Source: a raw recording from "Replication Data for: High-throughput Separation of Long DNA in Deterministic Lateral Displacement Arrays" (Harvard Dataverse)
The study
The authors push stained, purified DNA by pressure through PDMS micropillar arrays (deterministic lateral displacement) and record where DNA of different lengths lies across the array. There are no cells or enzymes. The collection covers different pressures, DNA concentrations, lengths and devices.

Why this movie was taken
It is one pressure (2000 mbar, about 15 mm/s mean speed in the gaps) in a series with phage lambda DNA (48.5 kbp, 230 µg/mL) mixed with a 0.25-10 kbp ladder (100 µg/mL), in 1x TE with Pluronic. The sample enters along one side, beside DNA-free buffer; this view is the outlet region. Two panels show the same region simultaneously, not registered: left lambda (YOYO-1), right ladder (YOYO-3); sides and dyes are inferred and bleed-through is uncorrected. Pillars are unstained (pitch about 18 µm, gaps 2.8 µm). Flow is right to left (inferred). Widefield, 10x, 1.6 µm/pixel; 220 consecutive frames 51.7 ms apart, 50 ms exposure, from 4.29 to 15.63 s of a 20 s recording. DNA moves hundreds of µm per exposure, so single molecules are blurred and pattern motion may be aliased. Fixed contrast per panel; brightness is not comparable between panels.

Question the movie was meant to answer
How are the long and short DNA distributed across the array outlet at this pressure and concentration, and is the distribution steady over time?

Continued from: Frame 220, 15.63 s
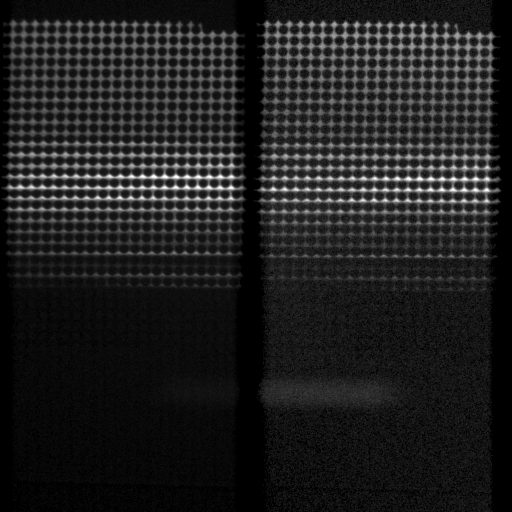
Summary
Pressure drives overlapping lambda DNA and a shorter ladder through tilted rows of posts. Molecules that follow the fluid should stay near the sample side, probably the upper wall, while those repeatedly bumped by posts cross into buffer. Flow is already established at 4.29 s. Throughout, DNA near the wall stays evenly spread and nearly steady, three to six lanes about a third of the way across carry a cusped peak, and a tail reaches about ten lanes farther, leaving the far side essentially DNA-free.

The peak's centre wanders over about 1.5 lanes, innermost near 5.1 s and outermost near 8.7 s, with further outward swings near 7.0, 11.0, 13.7 and 15.5 s, roughly every two seconds but irregular. The tail switches within about 0.05-0.1 s, and separate far streams recur beyond dim gaps (6.72, 8.17, 8.64, 13.35 s). Changes appear upstream and reach the downstream end within about one frame, which supports the inferred flow direction. Elastic stress from stretched, overlapping coils probably makes groups of molecules change lanes upstream, but intermittent clogging or snagging (12.37-12.42 s) is not excluded.

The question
The movie answers partly. Lambda's distribution is clear: an even wall-side population, a peak a third of the way across and a ragged displaced tail (4.29, 9.36, 15.63 s). It is bounded but not steady. The wall side hardly changes, the peak wanders and the tail switches from frame to frame (6.57-6.72, 8.17-8.28, 15.47-15.63 s). The peak averages about half a lane farther into the buffer late than early, too little against its wandering to call a trend.

The ladder is only partly resolved. Its panel follows lambda in every lane over time, so bleed-through or ladder carried with lambda must contribute, but relative to lambda it is about one and a half times stronger beside the wall than at the peak throughout, so short DNA is probably enriched there. In other recordings the same mixture is nearly motionless at 10 and 50 mbar and fluctuates at 500 mbar, so the unsteadiness grows with flow. That fits elastic instability, which is known to form waves in dense DNA and to disturb this kind of sorting (PMC10893274), but this movie does not measure stress.

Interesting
1. The peak and displaced edge of lambda change independently, moving oppositely by 8.38 s and retreating together by 9.05 s, with almost no correlation over the recording. Lane switching probably occurs locally along the array rather than through a whole-flow shift. I am fairly sure of the motion, less of the cause. Imaging inlet, middle and outlet together while lowering lambda concentration would test it; elastic switching should subside, while clogs should be visible.

2. Two speeds coexist in the peak. Streams move downstream at about 5-6 mm/s, as expected for fluid that is faster in the gaps, while compact patches between posts advance only about two posts per frame, near 0.7 mm/s (4.91-5.17, 8.38-8.54, 14.75-15.06 s). DNA is probably collecting in pockets between posts and being passed on as a slow wave. I am confident of the difference, less of the mechanism; faster imaging with tracer beads would show whether vortices fill and empty there.

3. Ladder is relatively enriched beside the wall (4.29, 15.63 s). Fixed uneven illumination alone is unlikely, because the ratio at the same lanes is more extreme at 50 mbar, falling from about three times its peak value at the wall to about half in the tail. Separation may therefore be weaker at high pressure. Confidence is moderate, since bleed-through and dye exchange remain uncorrected. Single-dye controls, ladder alone, and gel analysis of outlet fractions would test it.

